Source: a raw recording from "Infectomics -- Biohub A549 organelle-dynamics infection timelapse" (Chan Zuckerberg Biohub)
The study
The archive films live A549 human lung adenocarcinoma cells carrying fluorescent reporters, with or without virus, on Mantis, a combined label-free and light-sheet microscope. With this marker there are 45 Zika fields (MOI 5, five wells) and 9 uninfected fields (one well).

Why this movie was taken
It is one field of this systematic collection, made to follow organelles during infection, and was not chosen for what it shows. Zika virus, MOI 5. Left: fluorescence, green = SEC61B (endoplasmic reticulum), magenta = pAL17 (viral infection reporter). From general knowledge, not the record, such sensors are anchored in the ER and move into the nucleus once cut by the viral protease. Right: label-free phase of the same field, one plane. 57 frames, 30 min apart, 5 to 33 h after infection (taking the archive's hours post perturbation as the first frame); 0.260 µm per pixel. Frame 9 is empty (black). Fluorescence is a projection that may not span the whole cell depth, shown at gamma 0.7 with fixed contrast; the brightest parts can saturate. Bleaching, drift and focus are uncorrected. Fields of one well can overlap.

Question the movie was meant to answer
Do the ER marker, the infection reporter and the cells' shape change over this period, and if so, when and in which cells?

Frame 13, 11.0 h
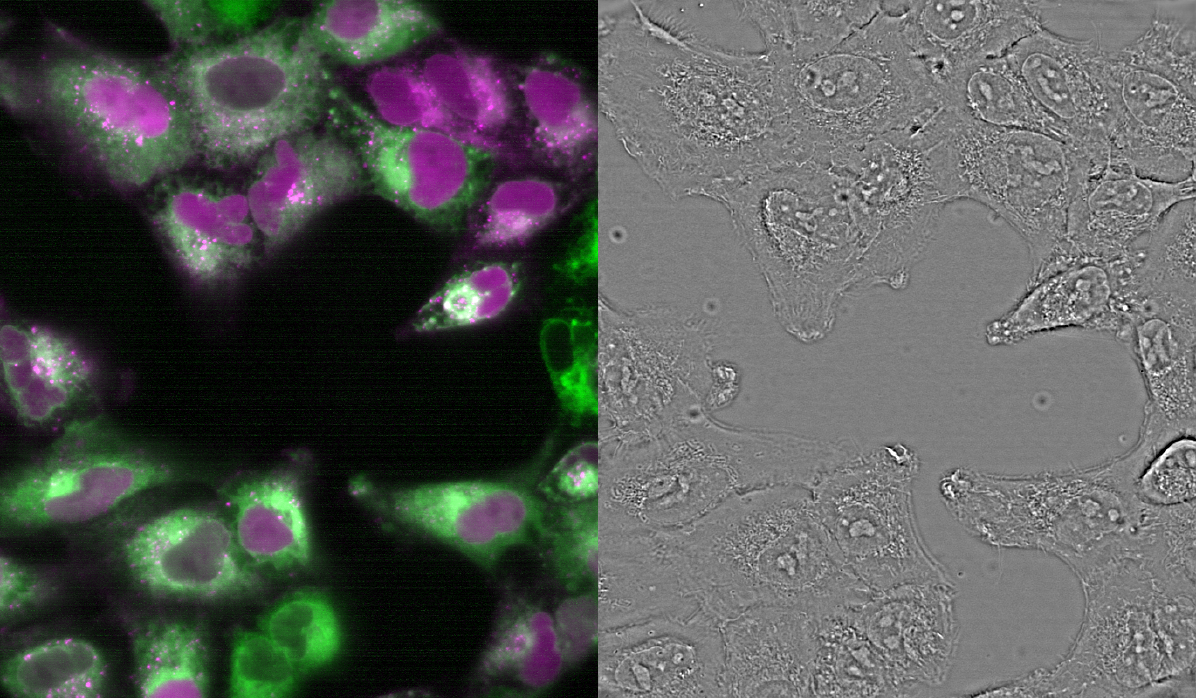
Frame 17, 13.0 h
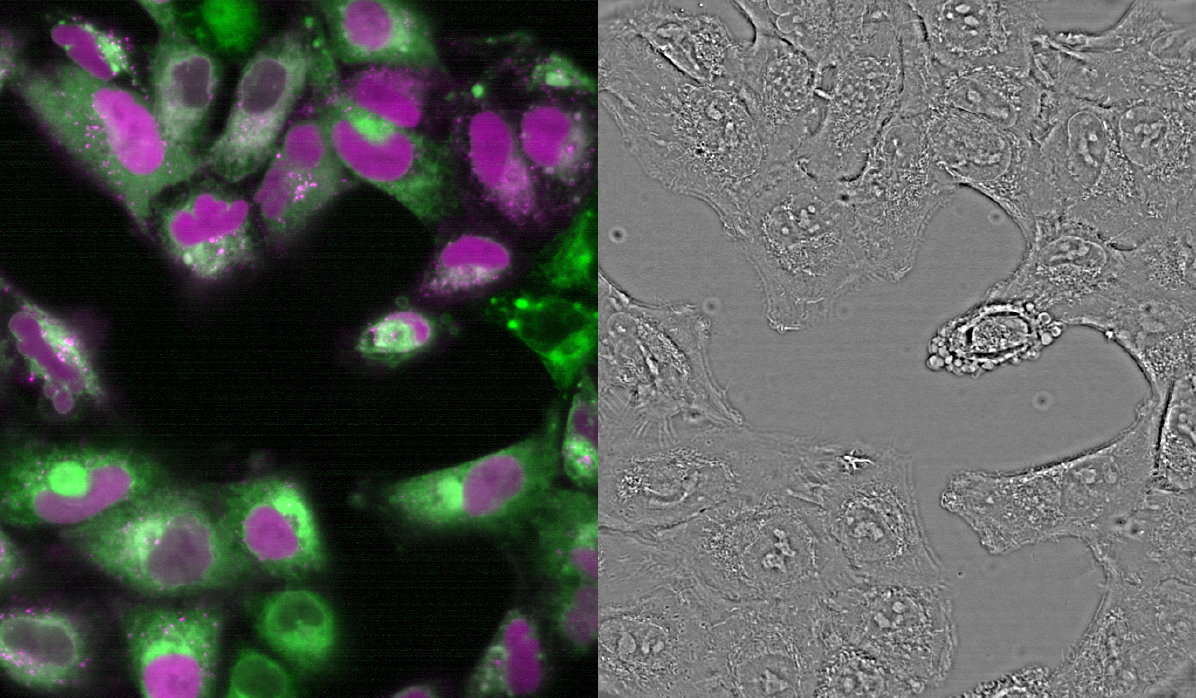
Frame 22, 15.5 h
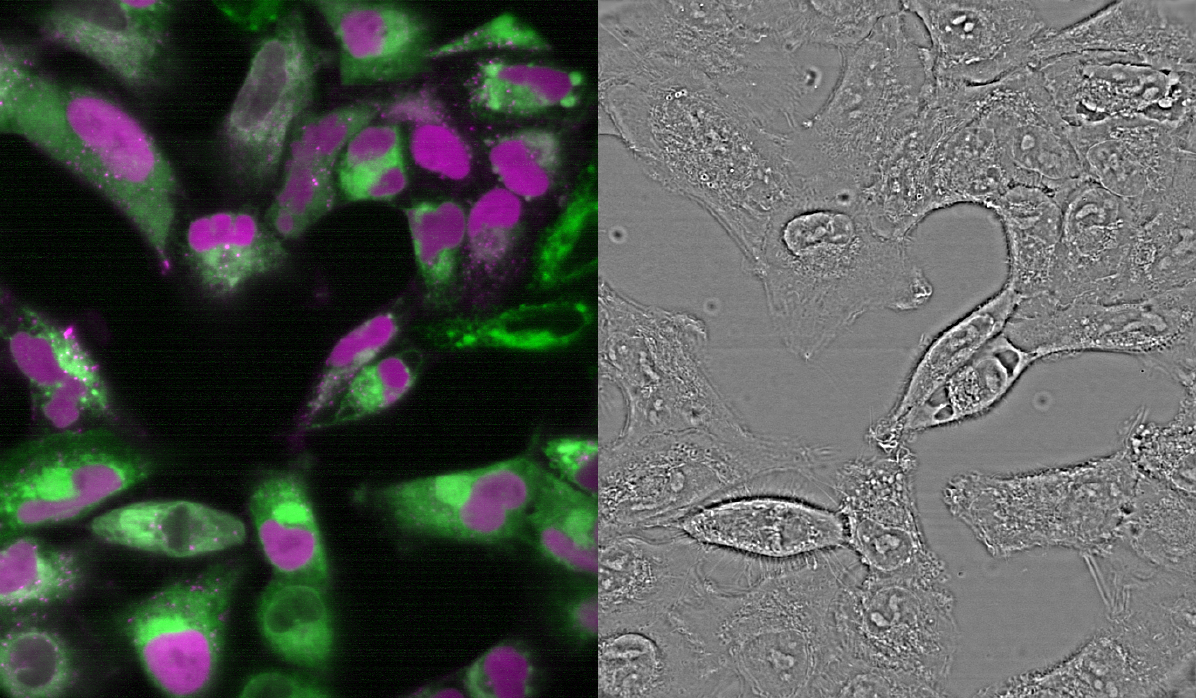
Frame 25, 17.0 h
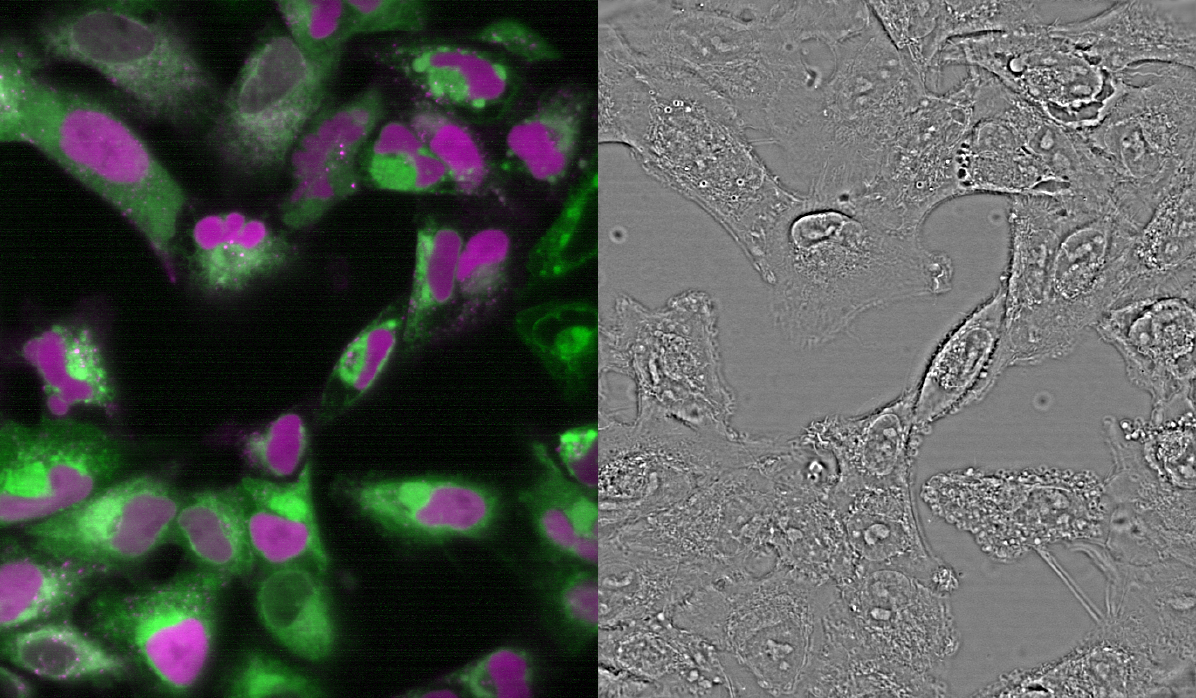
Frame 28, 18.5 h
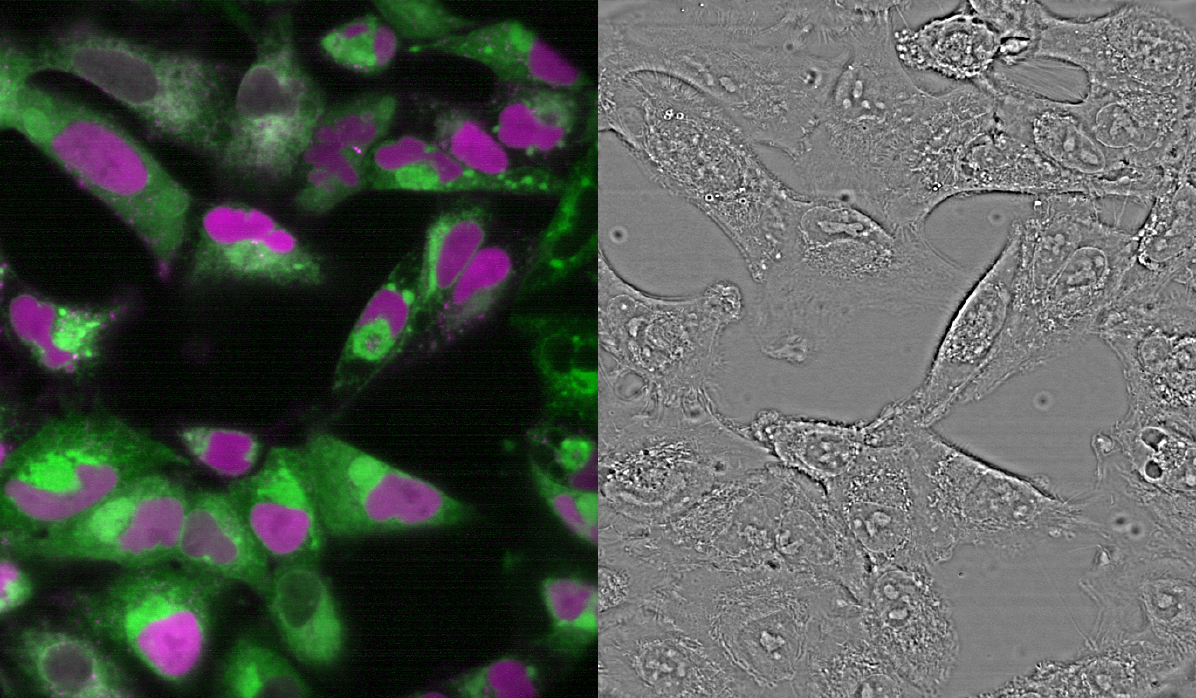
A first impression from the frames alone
An established ER body dissolves at mitosis and regathers within about an hour in the daughters. Seen: the ER mass cupped by a pAL17-rich nucleus disperses at rounding by 14 h, and SEC61B gathers again beside both daughter nuclei by 15-15.5 h, with one nucleus wrapped around it. Established: ER and Golgi are reorganised at mitosis. Inference: the body is dynamically maintained by interphase organisation, perhaps microtubules and the centrosome, rather than a permanently cross-linked inclusion, and its contents may be partitioned to both daughters.

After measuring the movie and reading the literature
ER clump splits unequally as infected cells divide
In 3 of 3 dividing cells from Zika-infected wells that we followed, the dense clump of endoplasmic reticulum beside the nucleus ended up brighter in one daughter at first, and within one to a few hours the other daughter also had a smaller clump.

The tests that would decide this, depth stacks, faster frames and a viral or microtubule label, do not exist for these data. What follows rests on three divisions in two infected wells and two uninfected divisions in one movie.

The reported event is real. A cell with a compact SEC61B mass cupped by a pAL17-positive nucleus rounds at 14.0 h and is two cells by 14.5 h. Both daughters have bright ER beside the nucleus by about 15-15.5 h.

"Dissolves" and "shared to both" are not shown. The brightest patch falls from 0.71 to 0.47 at rounding, but a band remains and then forms a crescent in the upper daughter, which holds the larger mass (1941 against 663 px above threshold at frame 22). Total signal in this cell halves and returns, so the projection or depth could have produced much of the fading.

Two more infected divisions were followed. In B the mass sits on one side of the plate (0.82/0.42) and goes to that daughter; it does not dim at metaphase. In C it sits on one side (0.96/0.50), is diffuse in the receiving daughter one frame later, and is dense again 30 min after that. Early inequality of peak ER is thus seen in 3 of 3 (p95 ratios 1.53, 1.76, 1.66; uninfected 1.25 and 1.28). Loosening is seen in 2 of 3.

Several measurements go against a strong reading. The inequality fades: ratios are 0.96 by frame 26 in A and 1.05 by frame 30 in C, where saturation compresses them. The poorer sister's mass is as concentrated relative to its own cytoplasm, or more so. Uninfected cells lose 15-18% of p95 on rounding, so only A exceeds that in brightness. Mother B's mass is no more concentrated than normal gathering in uninfected daughters, and its reporter is dim at division. Uninfected daughters also have indented nuclei around bright ER, so the wrapped nucleus is not a viral sign.

My reading is a mass that persists in part and is inherited unequally at first (0.6), with real loosening at even odds. That it is a viral compartment is inferred from published work; microtubule or centrosome control is untested, and drug results in the literature conflict.

No paper comes with the record. The nearest opened paper, PMC13288479, shows such one-sided clusters in Zika-infected A549; PMC1750924 shows one-sided inheritance of protein aggresomes. What is left as new is watching such an ER mass through division in three cells, a modest result.

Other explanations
1) Complete dissolution and fresh gathering (first reader). For: A peak -34%; C is diffuse at frame 27; daughters brighten. Against: residual band or crescent in A; a discrete one-sided mass at metaphase in B and C. About 0.15.
2) Depth or projection effect: the mass never changed, only moved or was compressed by the projection. For: summed signal in A halves and returns; uninfected p95 falls 15-18% on rounding. Against: in C the receiving daughter is well imaged yet diffuse at frame 27 (p95/median 1.52) and dense at frame 28. About 0.2 as the main cause of the apparent loosening.
3) Ordinary post-mitotic ER gathering. For: daughters of one uninfected division (U1) reach p95/median 1.9-2.2 beside indented nuclei; the other (U2) reached only 1.4-1.6 at the last frame measured. Against: no one-sided mass in 0 of 2 uninfected metaphases. Probably contributes to the sister's mass; about 0.3.
4) Unequal daughter size or tilt. For: uninfected U2 gave summed signal 449/1142 and p95 ratio 1.28 at frame 29. Against: infected early p95 ratios are higher, 1.53-1.76, but with only two controls the ranges are not tested statistically. About 0.2.
5) Microtubule or centrosome anchoring: untested. Nocodazole leaves Zika clusters growing and merging in HeLa; 2 h nocodazole does not disperse formed West Nile clusters in A549, early nocodazole prevents them.

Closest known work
Nearest opened: PMC13288479 (passages): Zika and West Nile vesicles and ER cluster on one side of the nucleus at the MTOC in A549, aggresome-like with a vimentin cage. Same cells and virus, similar-looking one-sided mass. Differs: no division filmed in the passages read.
PMC1750924 (passages): polyglutamine aggresomes stay at one spindle pole and pass to one daughter. Same pattern of inheritance. Differs: protein aggregate, no virus or ER mass; the sister is left free of it.
PMC10754076 (passages): live Zika ER clusters grow, merge and converge beside the nucleus, unaffected by nocodazole. Differs: no division in the passages read.
Abstract only: PMC13337110 (ER gathers at centrosomes in normal mitosis for symmetric inheritance), PMC5180086 (Zika mitotic abnormalities), PMC7708840 (Zika dense ER matrix).
Left as new: following such a mass through three divisions in live cells from infected wells.

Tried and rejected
Summed daughter signal as a measure of inheritance: rejected, an uninfected division was also unequal (449/1142) and the total is not conserved through rounding. Nucleus wrapped around the mass as a virus-specific sign: rejected, uninfected daughters have it too. Saturation: excluded for A; present in C mother, metaphase and daughters. Well B2 division, frames 10-16: mother had no compact body, not counted. Blank frame 9 lies outside the event. Missing and not run for lack of calls: more uninfected divisions, and the threshold-area measure in controls. Not possible on this data: depth, NS3/dsRNA, microtubule or drug tests.

